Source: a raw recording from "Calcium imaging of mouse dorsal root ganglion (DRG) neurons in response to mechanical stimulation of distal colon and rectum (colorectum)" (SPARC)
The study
The authors record DRG neurons ex vivo, with the ganglion still connected to the colorectum, to characterise how colorectal afferents respond to mechanical stimuli (distension, mucosal shear) and to chemical stimuli (acidic hypertonic solution, inflammatory soup), and where in the thoracolumbar and lumbosacral ganglia the responding neurons lie.

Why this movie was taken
It is one of many recordings across mice, ganglia and stimuli, not chosen for what it shows. It films the T13 ganglion of a male, 9.4 weeks, saline group. VGLUT2 neurons express GCaMP6f (brighter when calcium rises). The stimulus, read from the file name, is fluid flow along the colorectal lining (20-30 ml/min in the record); onset times are not recorded. Only a small share of the neurons serve the colon. Top: widefield fluorescence, reduced in size. Bottom: the same field, aligned, each spot's rise over baseline relative to its surroundings (black none, white 4%), lightly smoothed; it hides field-wide changes, and focus shifts, movement, debris or dust can light it up. 175 frames, 0 to 34.8 s, one kept in 20, so brief events can be missed. Scale not recorded.

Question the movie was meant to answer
Does fluorescence change in any individual neurons of this ganglion during the recording, and if so which, when and for how long?

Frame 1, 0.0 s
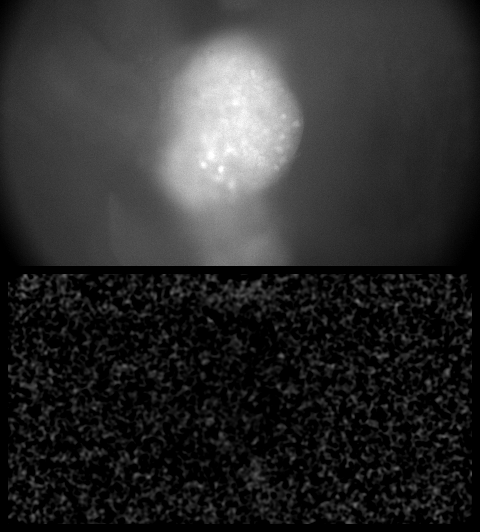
This T13 ganglion houses the cell bodies of sensory neurons whose axons branch toward both the spinal cord and the periphery; a paler, blurred trunk leaving one end is probably its nerve or root. Most of these neurons serve skin, muscle or other viscera, and only a few reach the colorectum. In a colonic afferent, flow shearing the lining could open mechanically gated channels in the endings, directly or through signals from the epithelium. Spikes would then travel up the axon, and those invading the soma would open voltage-gated calcium channels. Calcium binding brightens GCaMP6f within tens of milliseconds, and the signal fades over a second or so as calcium is cleared, so the experiment asks which somata receive that traffic.

At this moment no neuron shows a convincing calcium rise: the change map holds only fine speckle, as strong outside the ganglion as within it. The rounded somata clustered near the trunk end and scattered along one margin already stand out, but their steady brightness could reflect more GCaMP6f, higher resting calcium, injury during dissection, or simply better focus. Deeper neurons merge into a diffuse glow, so weak responses there could be missed. Whether flow has begun is unknown.

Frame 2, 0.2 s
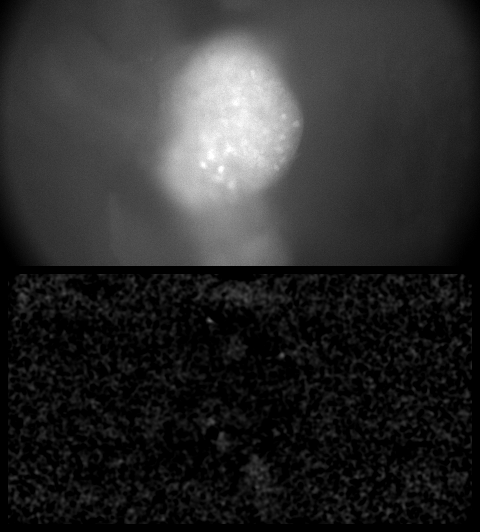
No neuron has clearly fired over these 0.2 s. The brightest somata near the trunk end keep almost the same GCaMP6f signal, so there is no sign yet of a spike burst loading them with calcium. Two of them coincide with faint patches in the change map, well below its 4% ceiling. A few spikes could produce so small a rise, but similar faint patches lie at the ganglion's edge by the trunk and beyond its opposite end, where a single soma's calcium cannot be the cause. None of these patches begins here, and the ganglion does not shift measurably between the two frames. They are probably a standing elevation above baseline, left by slow drift such as bleaching or focus, and become easier to see as the speckle weakens.

Two sharper points at the ganglion's margin are smaller than the resolved somata and match no obvious cell, so debris or edge movement is likelier than an afferent responding. A real response in the trunk-end cells should grow or decay over the next second while the edges stay flat.

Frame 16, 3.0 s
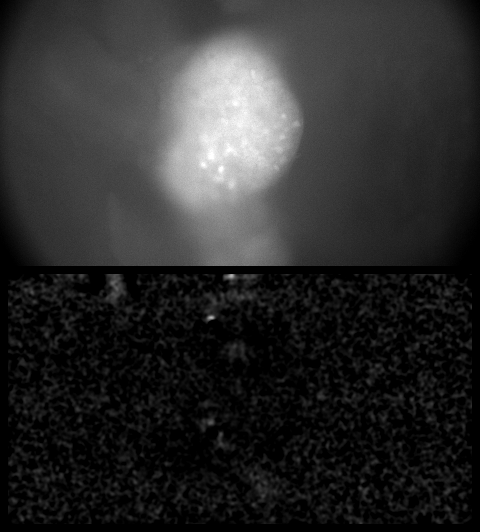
No neuron shows a convincing spike-driven calcium rise in these 2.8 s. The two trunk-end somata keep a faint, nearly level signal, neither climbing as they would during a growing burst nor fading over about a second as GCaMP6f usually does after one. Slow, steady firing could hold calcium at such a plateau, but the patches by the trunk and in the upper ganglion linger at similar strength, so a small standing offset in focus or position remains the likelier cause.

The strongest changes at 3.0 s are not in resolved somata. Patches appear in the tissue beyond the end opposite the trunk, and the sharp margin point, which flickered throughout, brightens again. No neuron is resolved at these places, so the surrounding tissue or loose debris has probably moved. Flow starting in the colorectum could tug on the attached tissue, but nothing here times its onset. If colonic afferents are already being stimulated, none has produced a detectable somatic response in this focal plane.

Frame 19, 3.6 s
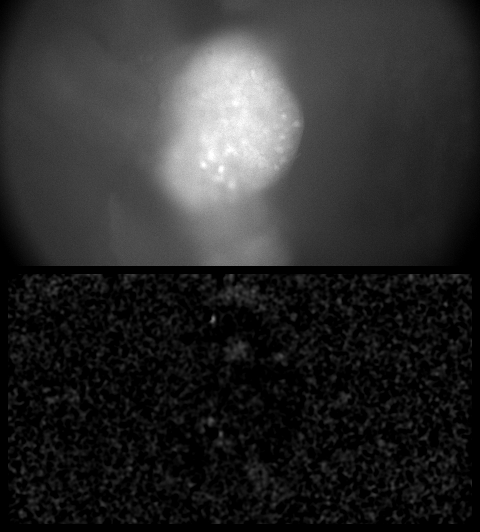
No neuron shows a convincing calcium rise during these 0.6 s; what changes is mostly the tissue around the ganglion. The broad patch beyond the end opposite the trunk holds until 3.2 s and is almost gone by 3.4 s, and the smaller one nearer the ganglion follows by 3.6 s. Tissue slipping back into place or focus would explain this better than neuronal calcium, since no soma is resolved at either site. The sharp margin point also shifts slightly and changes outline as it dims, as a loose particle or moving edge would and a fixed soma would not.

The two trunk-end somata keep their faint signal while those patches disappear, so they do not share that brief movement. A standing focus offset or steady low-rate firing remains possible. The upper-ganglion haze is slightly stronger but outlines no single cell, and a faint spot near the ganglion's free margin appears only at 3.6 s, so it must persist before it can suggest an afferent firing.

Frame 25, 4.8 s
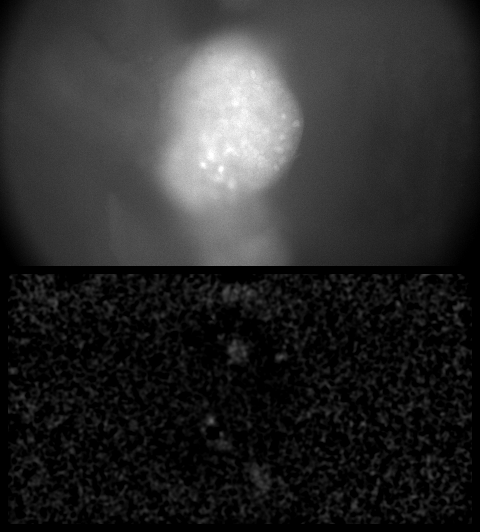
No neuron begins a lasting calcium rise in these 1.2 s, but the soma midway toward the trunk-end cluster may fire once or a few times: its GCaMP6f signal rises by about 1.5% at 4.0-4.2 s and is mostly gone by 4.4 s, barely visible in the change map. Of the two trunk-end somata, the one nearer the trunk loses its compact signal, leaving a fainter smear beside it by 4.8 s, while the other stays nearly level. Calcium clearing from the first cell after firing would dim it, but would not spread its signal past the soma. The ganglion does shift very slightly near 4.0 s, so movement or defocus is likelier, and the second cell's plateau remains unexplained.

The haze in the upper ganglion persists and becomes a little more compact. It spans several soma widths, so a deep, out-of-focus neuron or group firing slowly is possible. However, the trunk patch also persists, and it contains no resolved cell bodies, so a shared focus change remains plausible. The faint spot at the free margin fades near 4.0 s and weakly returns. Each rise is brief and little over 1%, so a few spikes are possible but not established. The sharp margin point disappears by 4.4 s, again as moving debris or an edge would.

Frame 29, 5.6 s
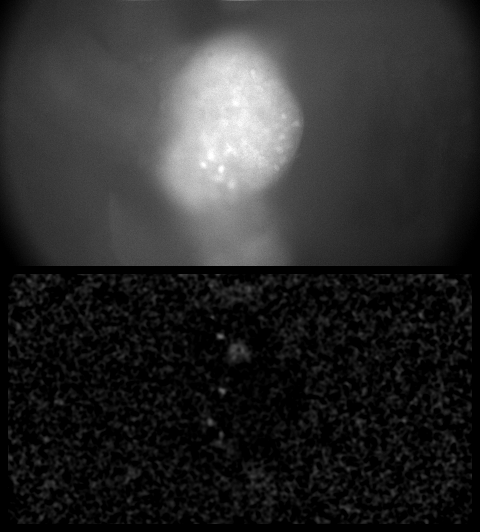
Two neurons probably begin firing here. One compact signal in the upper ganglion and one midway toward the trunk-end cluster appear near 5.4 s and strengthen by 5.6 s, each about the size of a soma. Spikes invading two cell bodies could load them with calcium this quickly. The midway signal sits on a round soma, although a faint one; the upper one matches no clear outline, so that cell may lie deeper. A shift is an unlikely cause: the ganglion stays in place to a small fraction of a soma width, and both signals are lone bright spots without the dark partner that displacement would leave. Their nearly shared onset could reflect a common input or chance.

The upper-ganglion haze persists while the trunk and free-margin patches fade, which weakens my suggestion that one focus change explains them all; a deep neuron or group remains possible. The trunk-end soma that had lost its compact signal regains a thin one, more like movement at the cell's edge than renewed firing.

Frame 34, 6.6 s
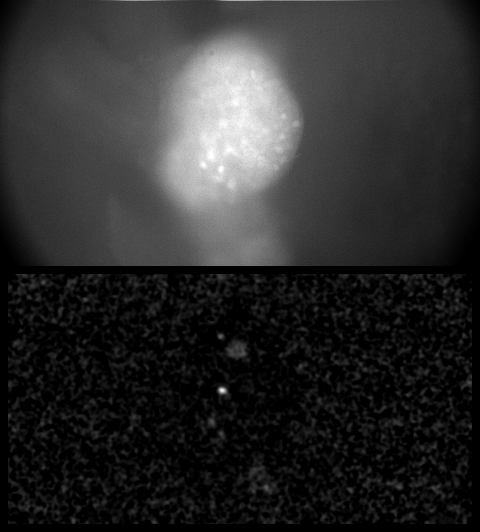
Two neurons now look to be firing, each on its own time course. The one midway toward the trunk-end cluster climbs in two steps: its GCaMP6f signal rises to about 3-4% by 6.0 s, pauses until 6.4 s, then jumps to about 5% by 6.6 s. At least two groups of spikes have probably reached its soma, with calcium entering faster than it can be cleared. The upper neuron peaks around 6.0-6.2 s and has fallen by more than half by 6.6 s, as GCaMP6f would after a short burst. Both signals stay compact and fixed while they diverge, which a shared shift could not produce.

Flow could have activated two colonic endings that adapt differently, but without an onset time, spontaneous firing or input from another organ is equally open.

The wider upper-ganglion haze stays nearly level, compatible with a deep neuron firing slowly but not proof of it. The trunk-end somata remain faint, with no burst, and the trunk patch waxes and wanes without a resolved cell.

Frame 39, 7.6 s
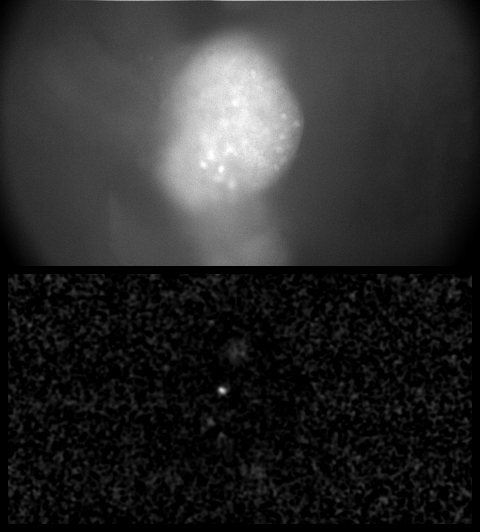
The neuron midway toward the trunk-end cluster reaches its strongest activity and then slows. Its GCaMP6f signal peaks at about 7% over its surroundings at 7.0 s and falls to roughly half that by 7.6 s, without moving. The elevation has now lasted about 2 s and was built in steps, so spikes probably kept reaching the soma until about 7.0 s and then became sparser, letting clearance catch up. In colorectal DRG neurons GCaMP6f separates spikes at up to about 4 per second [PMC6513768], so a decline this quick suggests that firing eased, not that the indicator was slow.

The upper neuron's signal sinks into the speckle by about 7.0 s, completing a rise and fall of roughly 1.5 s, which fits a brief burst. The two cells therefore differ in how long they respond, though a shared trigger is unproven.

The neighbouring haze becomes weaker and looser by 7.6 s, so a deep neuron may be slowing, but defocus is equally possible. The trunk-end somata show no burst.

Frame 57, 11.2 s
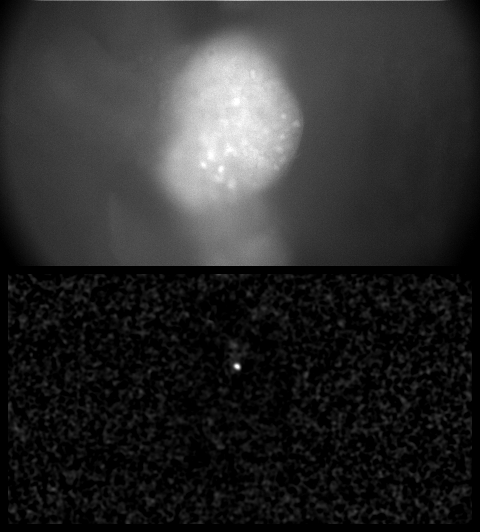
A neuron in the upper ganglion starts firing while the one midway toward the trunk-end cluster is winding down. The midway soma brightens once more at 7.8-8.4 s, probably from another group of spikes, then falls to near background by 9.4 s. Its response therefore lasted about 4 s, and the quick final fall suggests that spikes ended and calcium was cleared.

The upper neuron is a resolved soma just beside the haze. It gives a small, brief GCaMP6f rise of about 1.5% at 8.2-8.6 s and is back at baseline by 9.2 s. It then jumps to about 3% between 9.4 and 9.6 s, sags at 10.4 s and climbs again to nearly 4% at 11.0 s. So abrupt a rise fits spikes arriving at the soma, and the second climb suggests further spikes. It is not the cell that burst near 6 s, which lies five or six soma widths away. The overlap with the midway neuron need not mean that the cells interact, because separate peripheral input or spontaneous firing would suffice.

The trunk-end signals and the cell-free trunk patch have faded slowly together to almost nothing, favouring drift or defocus over firing there.

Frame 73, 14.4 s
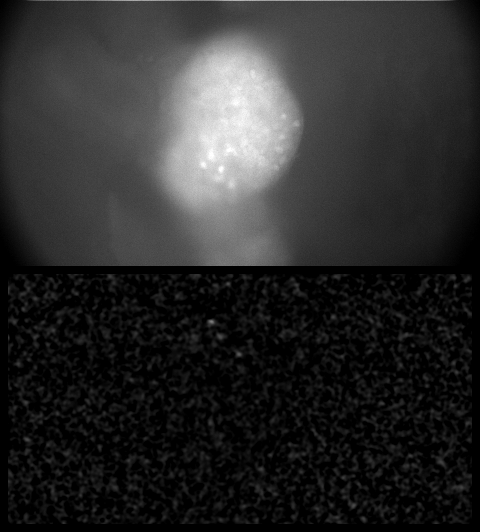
The upper-ganglion neuron beside the haze has stopped firing and is clearing its calcium. Its GCaMP6f signal stays near 3-3.5% until about 12.0 s, then declines in place to near background by 13.8-14.0 s, and the soma itself is now less bright in the fluorescence view. The response lasted about 4 s. A decline stretched over some 2 s is slower than one brief burst usually gives, so spikes probably thinned out rather than stopping at once, though a large calcium load could also take that long to clear. Adaptation at the ending and the end of a spontaneous burst would look alike here.

Two earlier responders probably fire again, weakly. The midway neuron rises by about 1.5% at 11.4-11.8 s and clears within a second, and the upper site that burst near 6 s gives a similar small rise at 14.4 s. Both suggest a few spikes in cells that are not simply spent after their first response.

The haze fades by 12.8 s, perhaps a deeper neuron quieting or a defocus change. From 11.8 s the sharp margin point near the end opposite the trunk flickers again, and at 14.4 s a weak spot lies near the silenced soma but not on it. Neither counts as firing.

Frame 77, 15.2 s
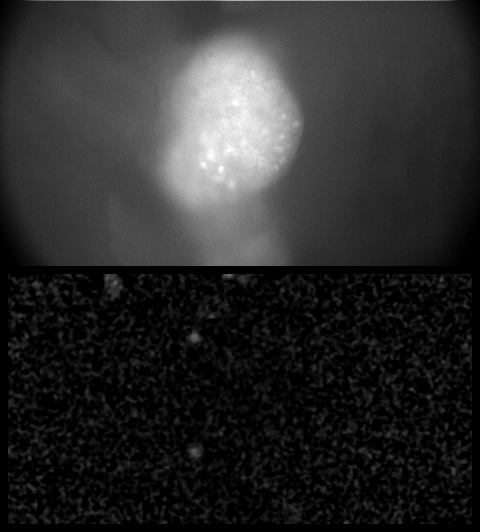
One possible neuron emerges and another strengthens, but neither yet shows a convincing calcium rise. The first lies in the blurred tissue near the trunk, just past the bright somata; its patch grows from about 14.6 s and is clear by 15.2 s. The second lies just inside the upper ganglion's margin and had already flickered weakly since about 13 s before brightening at 15.0-15.2 s. GCaMP6f would look like this if spikes were reaching two cell bodies, but their different starts do not point to a single shared input.

Neither site matches a resolved soma, and both patches are broader than those of the earlier responders, as deep, defocused cells would appear. A diffuse patch in the tissue beyond the opposite end also grows from 14.6 s, so local movement near the trunk-side patch's onset remains possible. Independent decays over a second or more would favour firing; joint disappearance would favour movement.

The upper-ganglion neuron beside the haze stays quiet. The small spots near it are nearly lost by 14.8 s.

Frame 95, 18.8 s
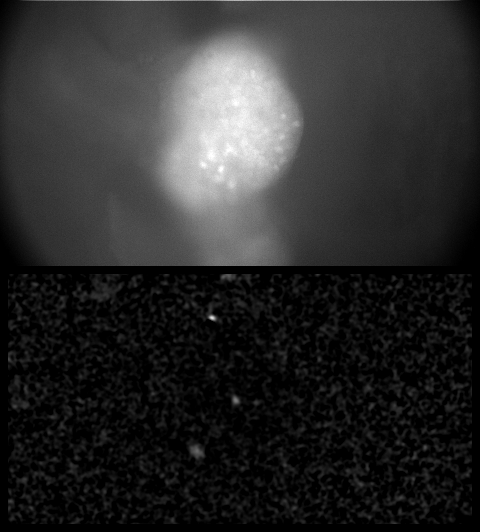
One neuron has probably kept firing through this interval: the blurred candidate near the trunk, just past the bright somata. Its GCaMP6f signal strengthens until about 17.6 s and has dropped only partly by 18.8 s. After a single burst it should have faded, so spikes probably kept replacing the calcium being cleared. The patch is nearly twice as wide as those of the clear responders, as a deep, defocused soma would be. In another recording of this field the same place brightened in the same round form for several seconds, without any change beyond the ganglion, which also favours a cell over movement. Without a cell outline the identification remains unproven.

The upper-margin candidate is faint by 15.8 s and nearly gone by 17.6 s. The patch beyond the ganglion is almost lost by 18.8 s, while much of the trunk-side signal remains.

A much sharper point on the upper margin grows from a thin streak and stays bright. It is smaller than a soma and has a dark partner beside it, so it is probably a displaced fleck. A compact mid-ganglion signal appears at 18.8 s, about three soma widths from the midway neuron, so it is a different cell if it proves to be firing.

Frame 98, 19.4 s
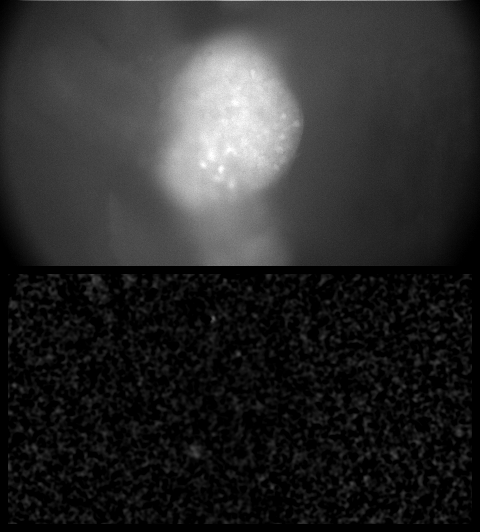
A mid-ganglion neuron probably fires a brief burst here. Its compact GCaMP6f signal, new at 18.8 s, peaks at a little over 2% near 19.0 s, is weaker by 19.2 s and almost gone by 19.4 s. That quick fall fits a few spikes and a small calcium load cleared within about half a second. It lies about three soma widths from the midway neuron, so it is a separate cell. In another recording of this field the same spot gave a much larger rise and decay, which supports a neuron being there.

The blurred candidate near the trunk and the sharp upper-margin point dim over the same frames, but not in step with it: the trunk-side signal slides down gradually from about 17.6 s, as a deep soma clearing calcium might, and the margin point drops abruptly after 19.0 s. The ganglion itself stays in place to within a few hundredths of a soma width, so one shared shift does not explain the three.

A tiny upper-ganglion spot from 19.0 s is too weak to count as firing.

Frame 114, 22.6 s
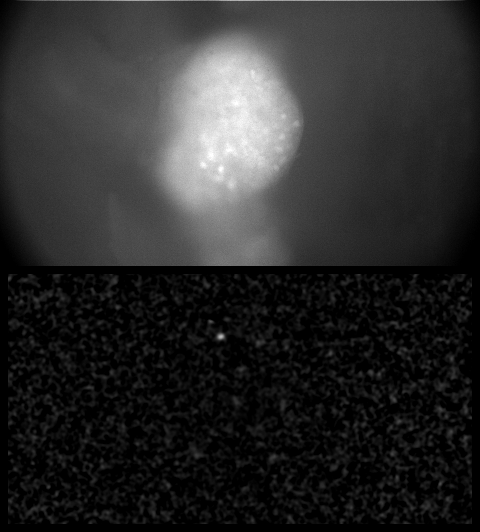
The upper-ganglion neuron that burst near 6 s is probably firing again. A compact, soma-sized calcium signal is absent at 22.0 s, appears at 22.2 s and reaches about 3.4% by 22.6 s, at the same place as the earlier burst. That rise within about half a second is as GCaMP6f would look if spikes had just reached a cell body. It lies deeper in the tissue than the sharp upper-margin point, which flickers at 20.4 and 21.8 s and is quiet as this signal peaks, so movement of that point is not the cause. No outlined soma clearly matches it, so the cell may be out of focus.

The mid-ganglion neuron fires a second small burst, rising by nearly 2% at 19.8-20.0 s and clearing by 20.8 s, and a weak rise at 22.4 s may begin another.

The blurred trunk-side candidate revives by 21.6 s and fades again by 22.6 s. A deep neuron firing intermittently could do this, but so could drifting focus. A faint spot close to the soma active at 10-13 s spans 21.6-22.0 s and does not strengthen enough to count as firing.

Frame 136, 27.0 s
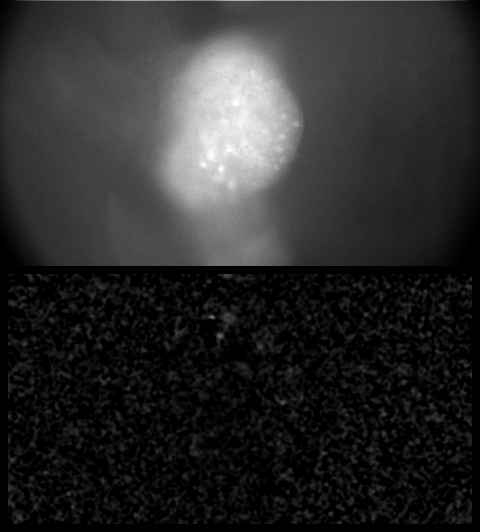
A mid-ganglion neuron fires here, with calcium rising and then clearing over about 3 s. Its compact GCaMP6f signal is present but weak from 23.2 to 24.2 s, jumps to about 3.5% at 24.8-25.0 s, then falls in place and is lost by 26.8-27.0 s. Scattered spikes probably came first and a denser group near 24.8 s, after which calcium was cleared. It is the cell that fired briefly near 19 and 20 s, about three soma widths from the midway neuron, so it is a repeat responder; the trigger is unknown.

The upper-ganglion neuron clears its burst of 22.6 s within a second, as expected for a few spikes, and gives weaker rises at the same place at 25.4 s, 26.2 s and again by 27.0 s. A blurrier spot several soma widths away at 23.4 s is the separate upper-margin site. The sharp margin point returns every 1.5-2 s through this period, but the upper neuron does not follow that rhythm, so intermittent firing explains it better than local movement. A broad haze beside it from 25.6 s outlines no soma and may be defocus.

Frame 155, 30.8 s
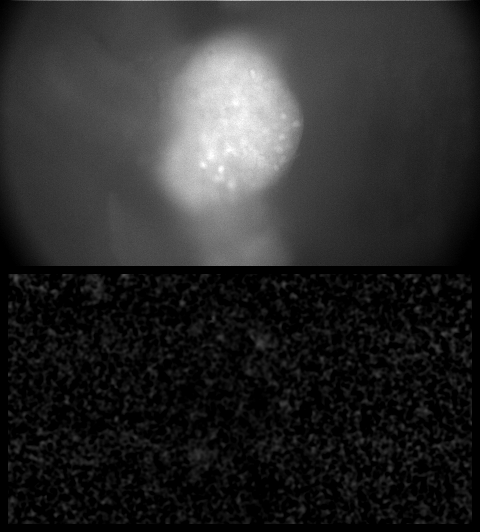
A neuron in the upper ganglion, on the free-margin side, probably fires here. Its compact GCaMP6f signal is weak until about 28.2 s, climbs to its strongest at 29.0-29.2 s, is still clear at 30.2 s and falls to a faint smear by 30.8 s. Spikes probably loaded it with calcium for about a second before clearance took over. It keeps its place while the sharp margin point flashes at 28.8 s, vanishes at 29.6 s and returns at 30.2 s, so one shared shift does not easily explain both. It lies just beside a resolved soma and about five soma widths from the one active at 10-13 s, so it is a different cell; a link to flow remains untimed.

The upper neuron that burst near 6 and 22.6 s fires again, reaching nearly 3% at 27.6 s and fading by about 28.4 s. A smaller rise at 30.4-30.6 s is less certain. The haze beside it weakens over the same time without sharpening into a cell. The broad trunk-side patch at 30.8 s appears with another beyond the opposite end, so it adds no clear evidence for a deep neuron's calcium.

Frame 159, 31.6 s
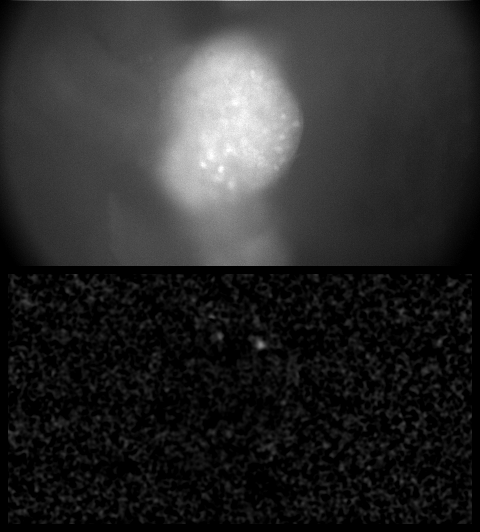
The upper-ganglion neuron on the free-margin side has probably resumed firing before fully clearing its earlier calcium. Its GCaMP6f signal tightens from the faint smear at 30.8 s, strengthens steadily from 31.0 s and is brightest at 31.6 s, in the same place. That gradual climb fits repeated spikes adding calcium faster than it is cleared, so the smear was a pause between bursts and not the end of activity. The signal sits on the flank of a resolved soma and not on its centre, so the active cell is probably a dimmer neighbour of it.

The other upper neuron gives another brief, weaker rise of just under 2% at 31.4-31.6 s, in the place where it fired before. The margin point glints faintly at the same time, but the two have not kept step earlier, so a few spikes are the likelier cause.

The trunk-side patch disperses by about 31.4 s, after the one beyond the opposite end has gone, without outlining a soma; this gives no support for a deep neuron.

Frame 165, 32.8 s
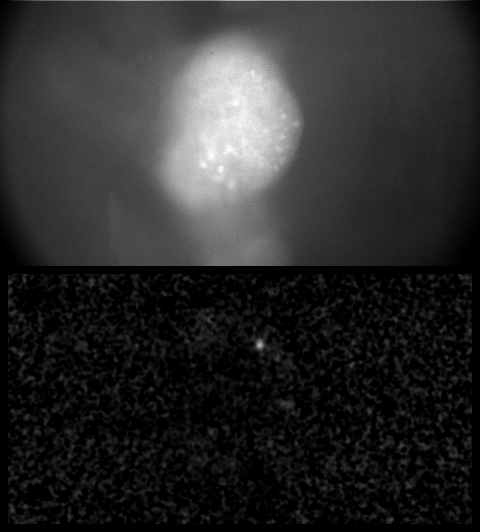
The upper-ganglion neuron on the free-margin side is probably still firing, with spikes at first outpacing and then only matching clearance. Its GCaMP6f signal climbs in place, tightens into a round spot by about 32.2 s, is strongest at 32.4-32.6 s and eases slightly by 32.8 s, whereas one short burst near 31.6 s should have faded noticeably by now. Sustained input from a slowly adapting ending would produce so long a rise, but so would ongoing spontaneous firing.

The other upper neuron is quiet again by about 32.0 s, leaving only loose haze, as expected after a few spikes; the free-margin-side neuron clearly does not depend on it. A weak, steady elevation among the resolved somata along the free margin has lasted for several seconds without a rise and decay of its own, so slow drift in focus or brightness is likelier than firing there. A new faint spot, between those somata and the active neuron, is just detectable at 32.8 s.

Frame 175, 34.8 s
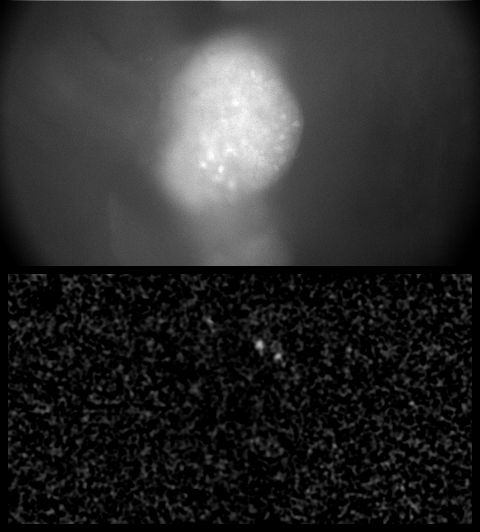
A second neuron in the upper ganglion probably starts firing while its free-margin-side neighbour is still active. The neighbour's GCaMP6f signal dips at 33.2 s, then climbs in place to its brightest at 34.4-34.6 s, about 4%, so spikes probably slowed and then quickened. This refines my reading of sustained input: firing seems to have waxed and waned over nearly 4 s. Its dimmer signal at 34.8 s may mark calcium clearance, but the map's speckle is stronger there.

The second signal lies three to four soma widths toward the free margin. It stays weak until about 33.8 s, then becomes compact by 34.2 s and reaches about 3% by the end. It keeps its level as the first dims, favouring separate calcium loads. No clear soma outline confirms it, but in another recording of this field, probably during distension, the same spot rose and fell by more than 5% over about 4 s while this neighbour stayed flat. That makes a separate neuron much likelier than movement. Shared input could still have recruited both here.

The weak elevation among the free-margin somata fluctuates without becoming a response. The recording ends with both upper signals present, so their durations and any link to flow remain unresolved.

